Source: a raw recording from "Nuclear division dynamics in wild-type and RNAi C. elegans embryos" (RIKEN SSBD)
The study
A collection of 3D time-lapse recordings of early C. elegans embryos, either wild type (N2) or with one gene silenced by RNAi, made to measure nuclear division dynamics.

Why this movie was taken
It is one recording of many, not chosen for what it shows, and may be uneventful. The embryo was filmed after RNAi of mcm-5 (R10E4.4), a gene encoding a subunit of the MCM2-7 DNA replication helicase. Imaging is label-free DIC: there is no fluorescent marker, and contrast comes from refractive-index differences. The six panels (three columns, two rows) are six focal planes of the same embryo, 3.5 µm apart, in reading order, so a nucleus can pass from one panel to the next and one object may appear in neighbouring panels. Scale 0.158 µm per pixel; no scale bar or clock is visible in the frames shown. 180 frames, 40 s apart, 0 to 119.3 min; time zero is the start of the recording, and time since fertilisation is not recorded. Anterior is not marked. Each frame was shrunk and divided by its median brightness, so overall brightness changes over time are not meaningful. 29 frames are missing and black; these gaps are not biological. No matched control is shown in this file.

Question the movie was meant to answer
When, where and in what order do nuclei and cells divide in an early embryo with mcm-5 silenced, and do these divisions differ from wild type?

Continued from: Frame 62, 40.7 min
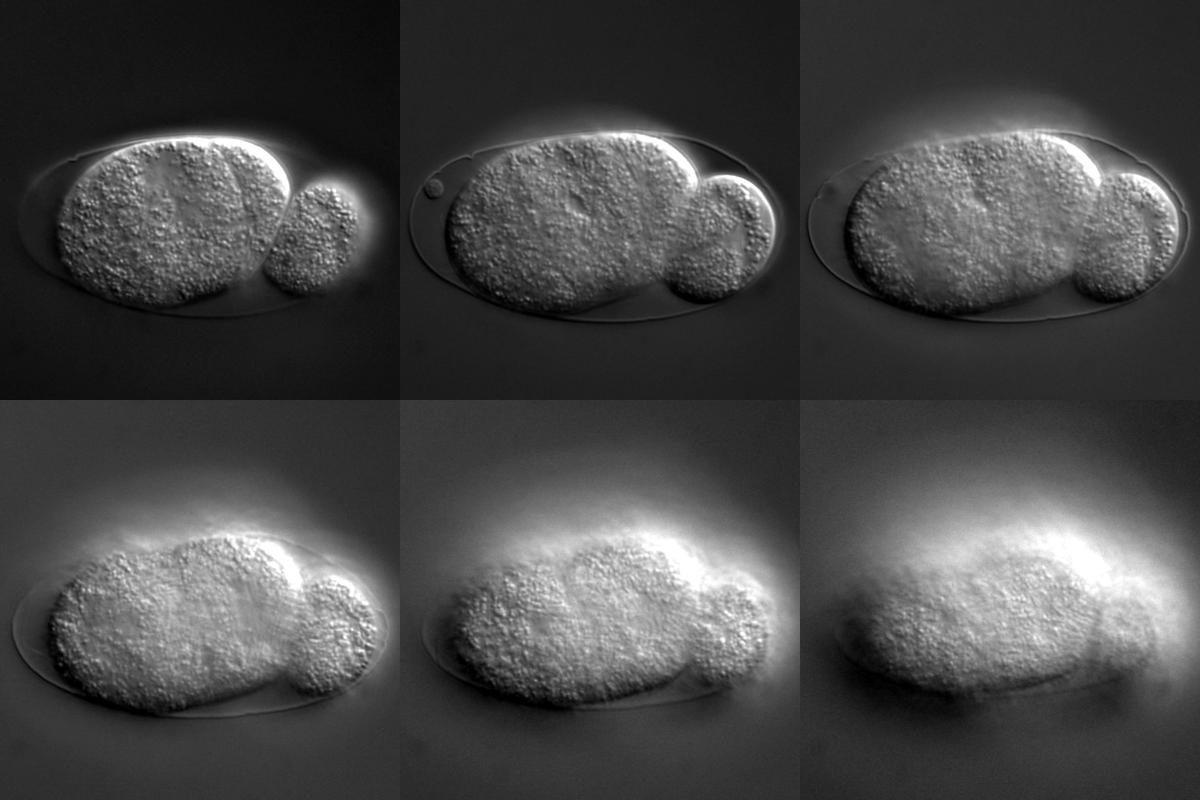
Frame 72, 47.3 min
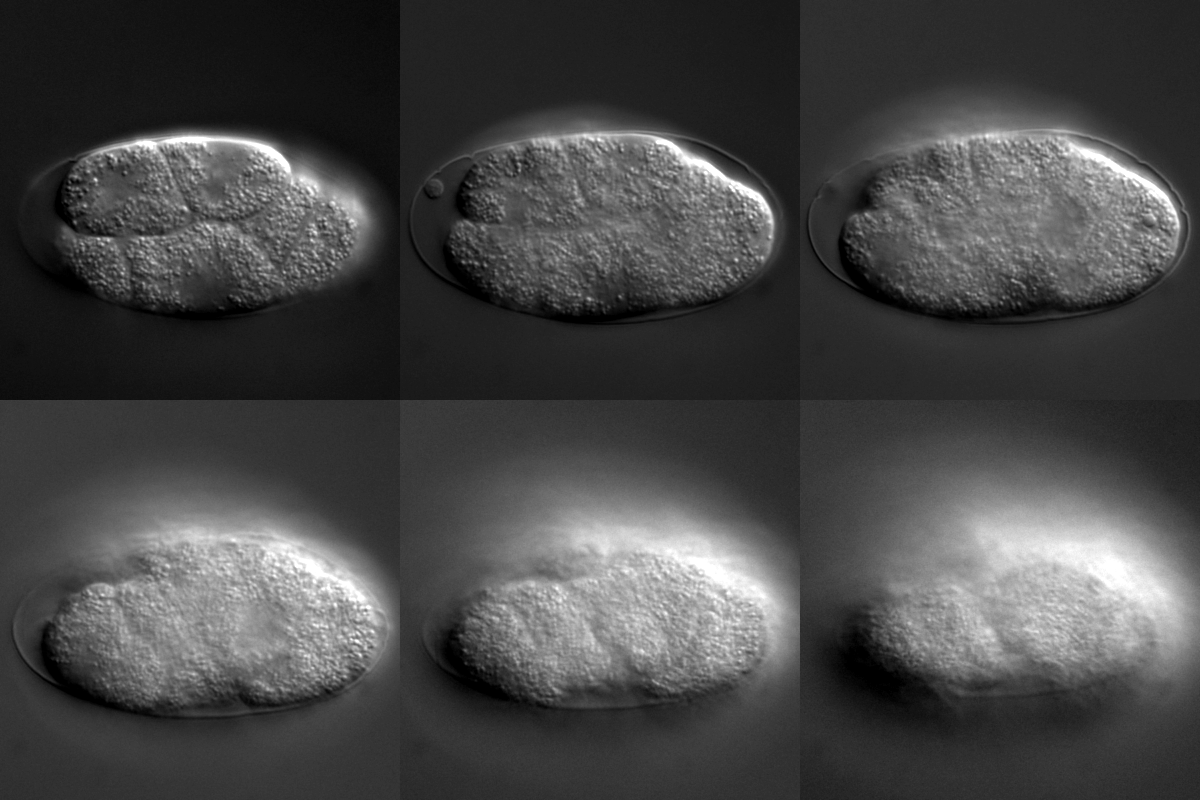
The merged mass re-enters cleavage and cuts itself into several cells almost at once. At 42.0-44.0 min a deep notch indents its lower flank, well anterior of the P2 neck, leaving a large posterior lobe. By 46.0 min the anterior end is cleft, and by 47.3 min boundaries in the shallowest plane outline about four cells in front of the posterior ones. At depth an oblique boundary sets off a lower anterior cell. Elsewhere the anterior cleft ends in continuous granules, so some furrows are still partial.

The mass probably holds several centrosome pairs, whose asters specify furrows together. Clear zones in the upper and lower cells fit such asters or spindles. About 16 min after AB's furrow, this matches the AB daughters' cycle in a wild-type recording, suggesting that the cytoplasmic and centrosome clocks run despite poor nuclei.

P2's neck flattens as the posterior cells spread together. Its boundary stays outlined in the shallowest plane and is still a straight line two planes deeper at 46.0 min; at 47.3 min it is lost at depth, through tilt or partial reopening. P2 may therefore remain a separate cell. A small round clear spot in the upper posterior cell is probably the first nucleus to re-form; whether these furrows hold will test abscission.

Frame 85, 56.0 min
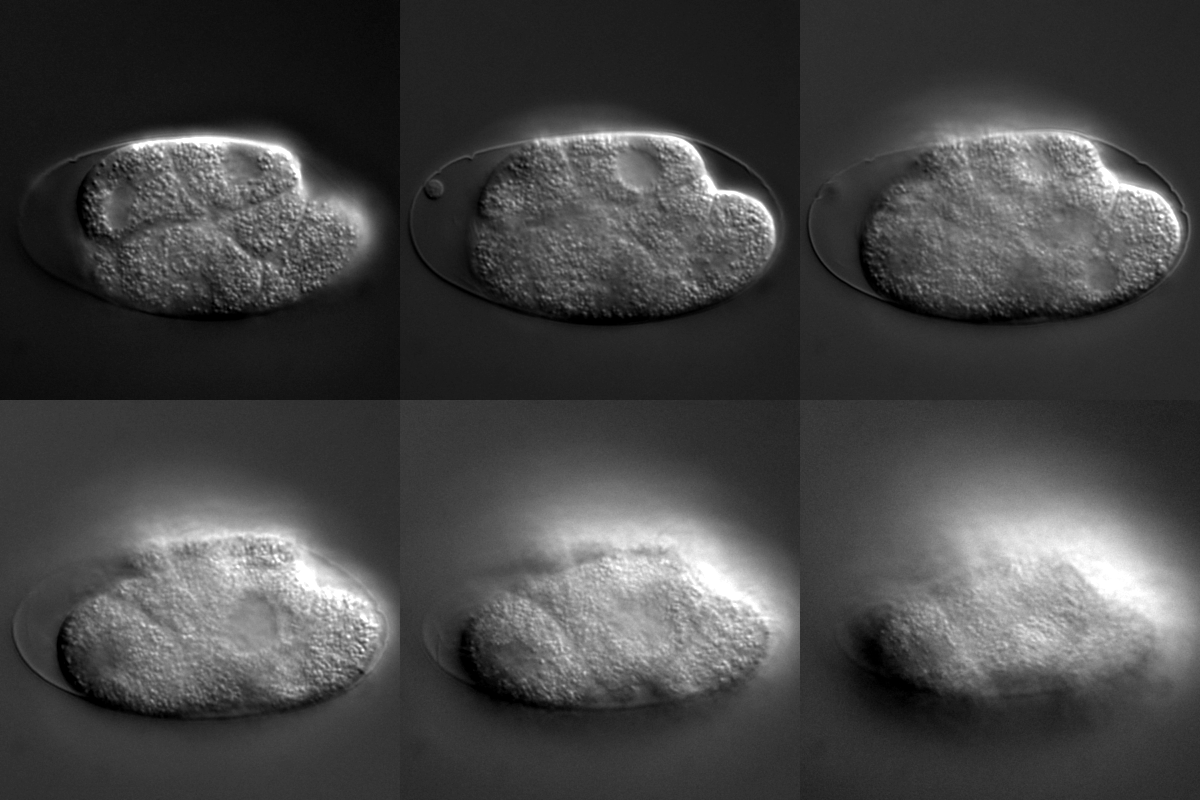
The partly divided embryo loses several furrows and enters an interphase-like state, then its posterior rounds up. The anterior cleft fades by about 50 min, the lower-flank notch flattens from 52.0 min, and the boundary between the lower shallow cells is lost. Other partitions hold: a long contact beneath the upper cells persists in the shallow plane, and the oblique boundary of the lower anterior cell stays visible at depth throughout. Furrow failure is therefore selective. Chromatin bridges could have blocked the failed furrows; weak contractile rings or imaging damage remain possible.

Nuclear re-formation is better than before: a round clear nucleus in the upper posterior cell enlarges from 48.7-50.0 min. Other clear areas, likely nuclei, occupy deeper posterior cytoplasm without clear boundaries between them, consistent with a shared compartment. DIC cannot show whether their DNA is complete.

Between 53.3 and 56.0 min, a deep notch sets off a rounded posterior lobe. A boundary in front of the lobe remains traceable in the shallowest plane through most of this interval and reappears in a middle plane by 56.0 min, which favours P2 having survived as a cell that now rounds, over a new cleavage. At other depths the granules look continuous, so full separation is unproven.

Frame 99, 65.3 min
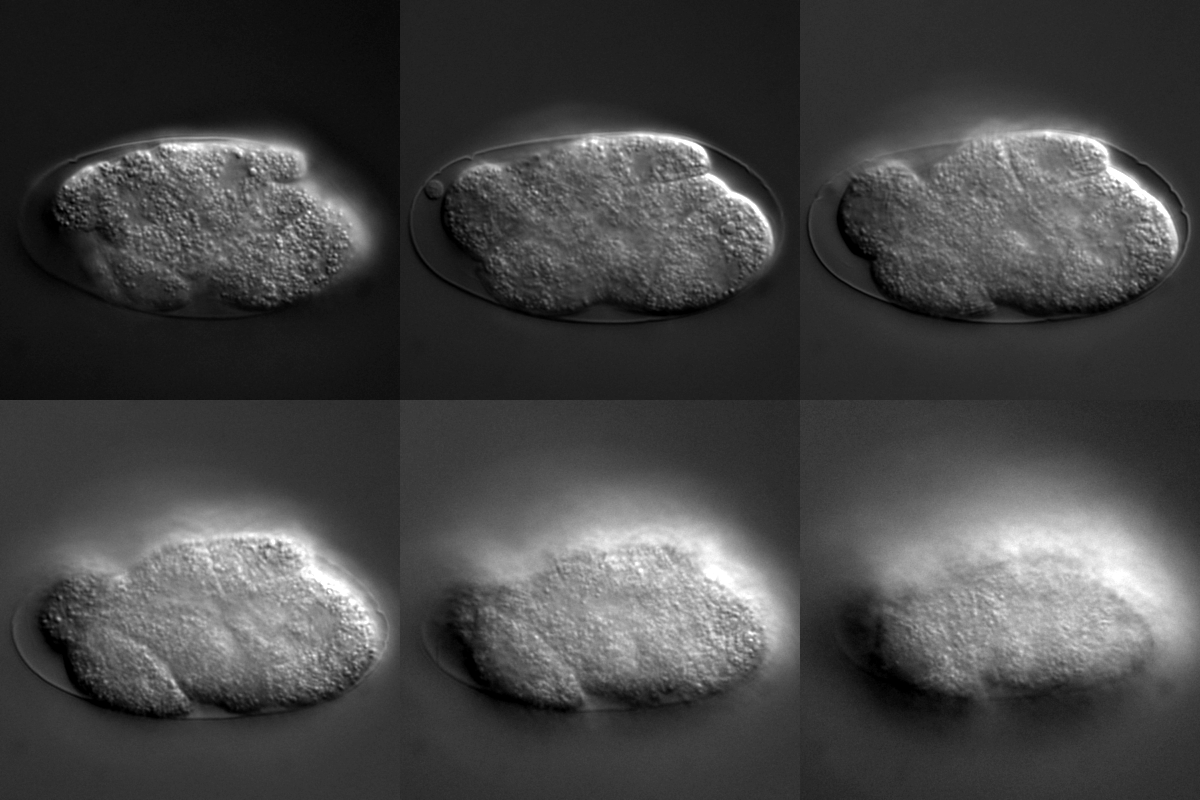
The partly merged embryo enters another round of cleavage, with some of its earlier partitions still in place. The upper anterior and posterior cells are divided by a curved boundary at 57.3-59.3 min. By 60.6 min it fades in the shallowest plane, but a line around the posterior cell remains one plane deeper until about 61.3 min. The contact has thus probably tilted or flattened, and the two cells, each with a clear, probably nuclear area, need not have merged.

These clear areas disappear between 62.0 and 64.0 min, consistent with nuclear breakdown and mitosis. Contractility then reshapes the cortex quickly: the anterior end bulges, the lower flank indents, and by 65.3 min the oblique deep boundary of the lower anterior cell has deepened into a cleft. That boundary was already there before this wave, so at least one partition has outlasted the previous interphase. Several spindles or asters probably direct these contractions, some 18-20 min after the previous wave.

The posterior lobe, sharply outlined at 60.6-62.0 min, then broadens, and its boundary fades from view. In DIC this could be a tilted contact as neighbours round up, or a partial reopening. Cycling thus continues with incomplete partitioning; chromatin bridges remain a plausible but unseen cause.

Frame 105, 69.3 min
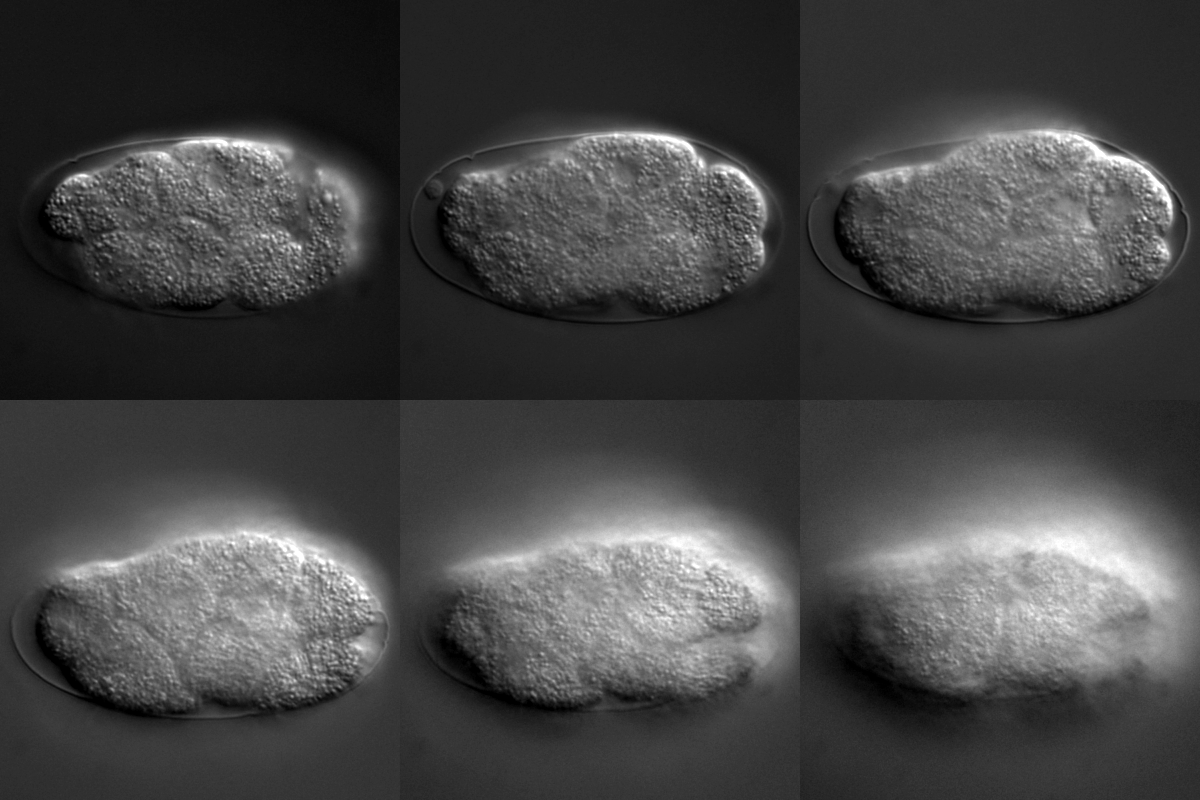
The embryo's anterior contraction is relaxing while its posterior begins to cleave, so the old difference in timing between the AB and P regions partly survives. From 66.0 to 68.0 min the anterior bulge smooths and the lower-flank notch becomes shallower, as expected when mitotic cortical tension falls. The oblique boundary of the lower anterior lobe persists at depth, and shallow cells keep visible borders, so these partitions have not all regressed.

At the posterior, the boundary with the main mass is sharp again from 68.0 min, so the posterior lobe is still set apart, probably as P2. By 68.6-69.3 min a cleft enters from the posterior pole in middle and deep planes, splitting this region into two lobes roughly along the long axis. Its speed suggests an actomyosin furrow, probably placed by a spindle lying across the axis.

The furrow is still partial. If the lobe is P2, it divides about 32 min after P1, whereas P2 in a wild-type recording appears to divide within about 22 min, so the P lineage seems to fall further behind. Checkpoint delay could explain this, but DNA bridges and checkpoint activity remain unseen.

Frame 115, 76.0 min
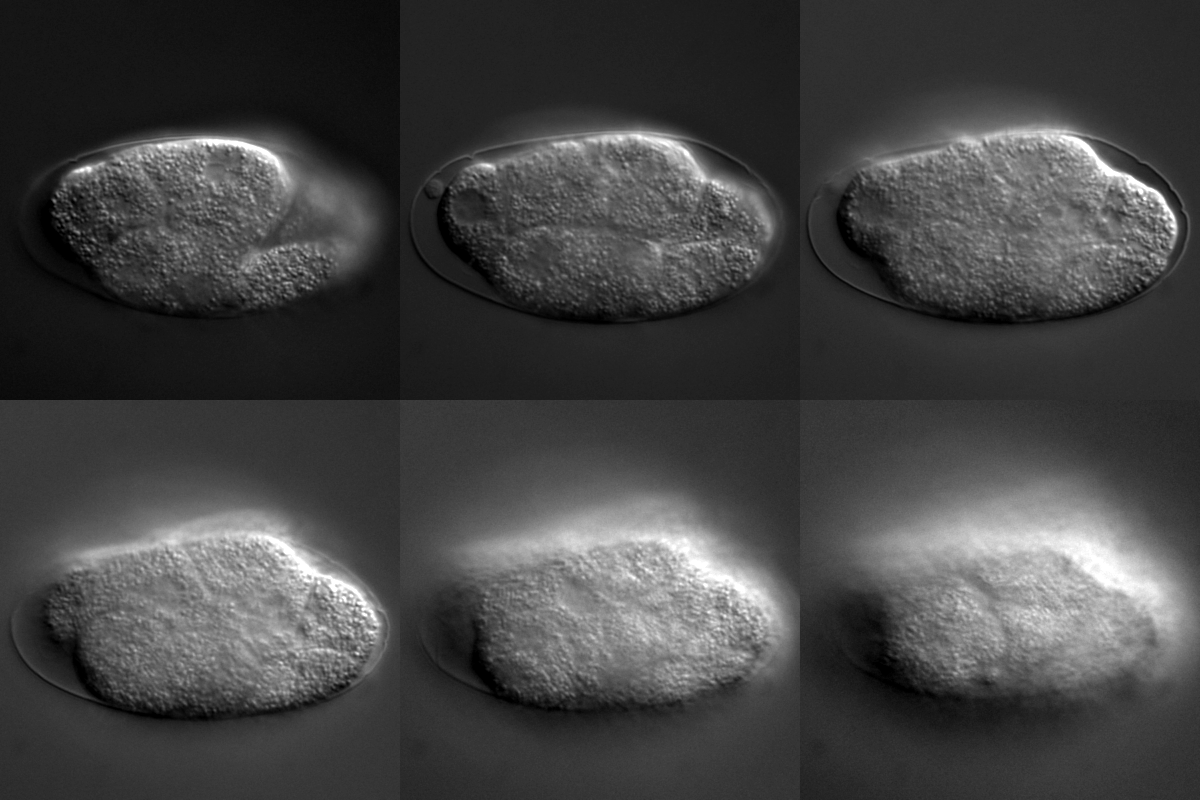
The embryo passes from cleavage back towards an interphase-like state, and the new posterior furrow becomes partial. At 70.6-71.3 min a cleft from the posterior pole meets a long boundary running forward into the main mass, while the deeper part of the cleft is already closing. By 74.0 min the pole is smooth in the middle planes and its granules look continuous there. In the shallow planes, however, a boundary still outlines a lower posterior lobe to the end of the interval, so the partition is lost only at some depths or has tilted out of view.

The lower anterior cell's oblique boundary can no longer be followed down to the flank by 74.0 min, although an arc of it remains above the cell; whether it has reopened or changed shape is unclear. A contact between upper and lower shallow cells persists, so regression is again selective.

A round clear area near the anterior tip, distinct from 74.6-76.0 min, and another in the upper posterior cell probably mark re-formed nuclei. Nuclear envelopes therefore appear able to rebuild even where partitions are poor; unresolved DNA could block abscission, but remains unseen.

From 74.6 min the upper posterior cortex rounds up and draws away from the eggshell, cutting a step against the posterior lobe. This could be renewed contractility or reshaping after furrow loss; no new division is evident.

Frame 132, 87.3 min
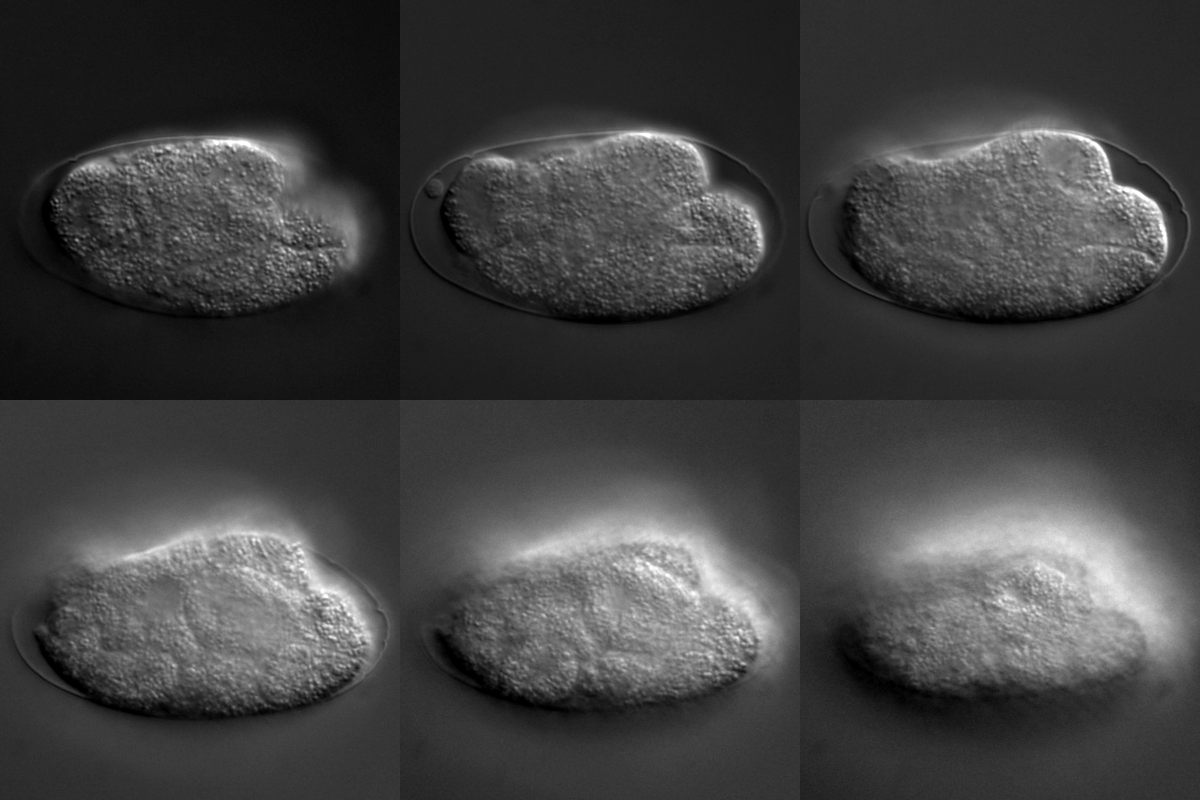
The embryo goes through another cleavage wave, but one nucleus stays out of it. A large, round nucleus at the anterior tip remains smooth and intact from about 77 to 85-86 min, while neighbouring cells furrow, and loses its outline only around 87 min. Its cell is therefore several minutes behind; a local checkpoint delay or abnormal DNA content could cause this.

The step behind the upper posterior cell deepens into a sharp notch by 81.3 min and persists, favouring renewed contractility over passive reshaping. From 80.0 to 83.3 min new transverse boundaries cross the upper shallow cells, and a lower-flank notch peaks near 83.3 min. That notch is gone by 87.3 min and the long upper-lower contact has faded, so some furrows regress again. Curved boundaries still outline cells at depth, including a rounded lower anterior cell, making partitioning patchy.

The posterior lobe follows at 85.3-87.3 min, when a cleft enters from its pole across several planes, about 3-4 min behind. Both waves recur roughly 17-18 min after the last, so the cytoplasmic cycle and regional timing apparently survive despite poor partitioning.

A smooth clear area in the upper posterior cell at 87.3 min is probably a re-forming nucleus. Failed abscission over unresolved DNA remains plausible, but chromatin is invisible here.

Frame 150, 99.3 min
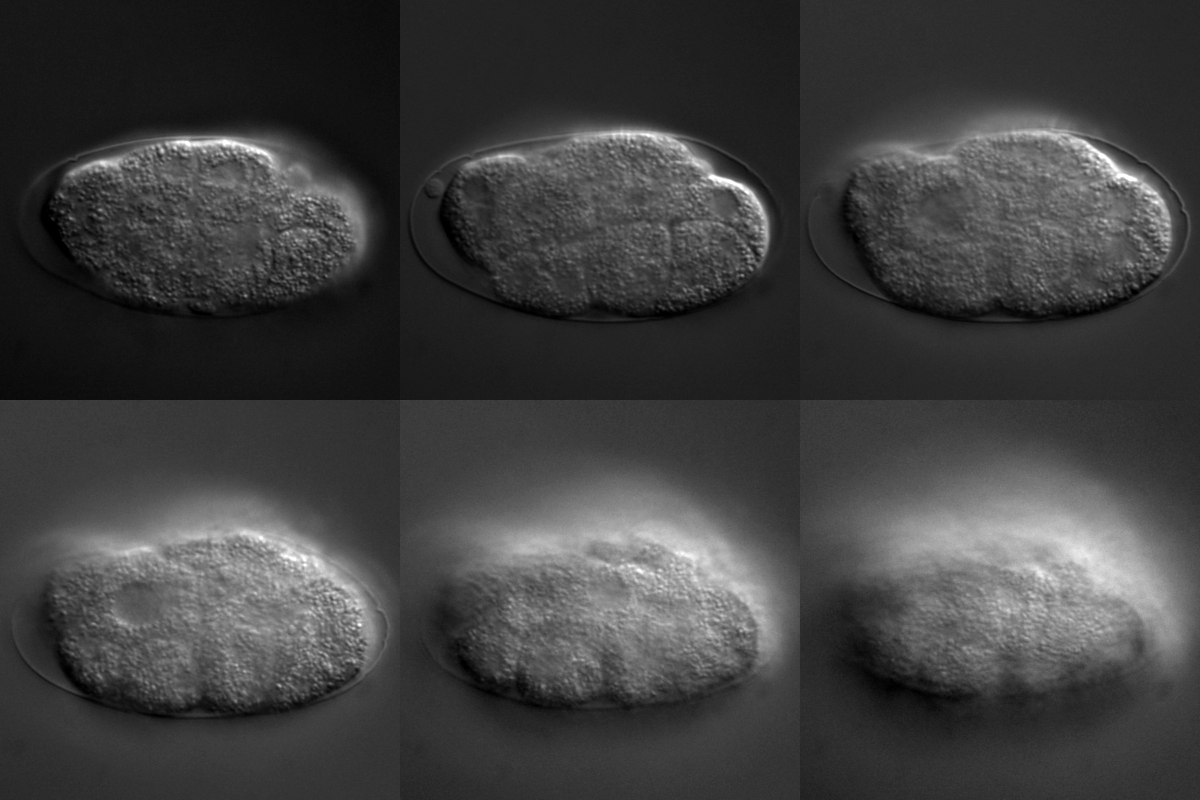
The embryo returns to a mostly interphase-like state, but its regions no longer cycle clearly together. The posterior cleft closes at the surface in middle planes by about 91.3 min, but a curved boundary continuing from it stays traceable in shallow planes and still outlines a lower posterior lobe at 99.3 min. This partition therefore seems to survive, its two cells flattening against each other.

At the anterior tip, whose nucleus has just been lost from view, a notch sets off an upper bulge from 88.0 to about 93 min, consistent with a late, local contraction or furrow. A new transverse boundary also grows inward from the lower flank at 91.3-93.3 min and remains traceable, with a small notch, at 99.3 min. Both form between the expected waves, which suggests that some cells now lag their neighbours; the lower boundary's inner end does not visibly complete a partition.

A large, round nucleus in the anterior half becomes distinct at about 95-99 min, so nuclear re-formation continues. Meanwhile the step behind the upper posterior cell shallows as that cortex relaxes, and the shallow upper surface becomes scalloped by 99.3 min. The next wave may be starting, but this intact nucleus argues against mitosis there yet. DNA content remains unknown.

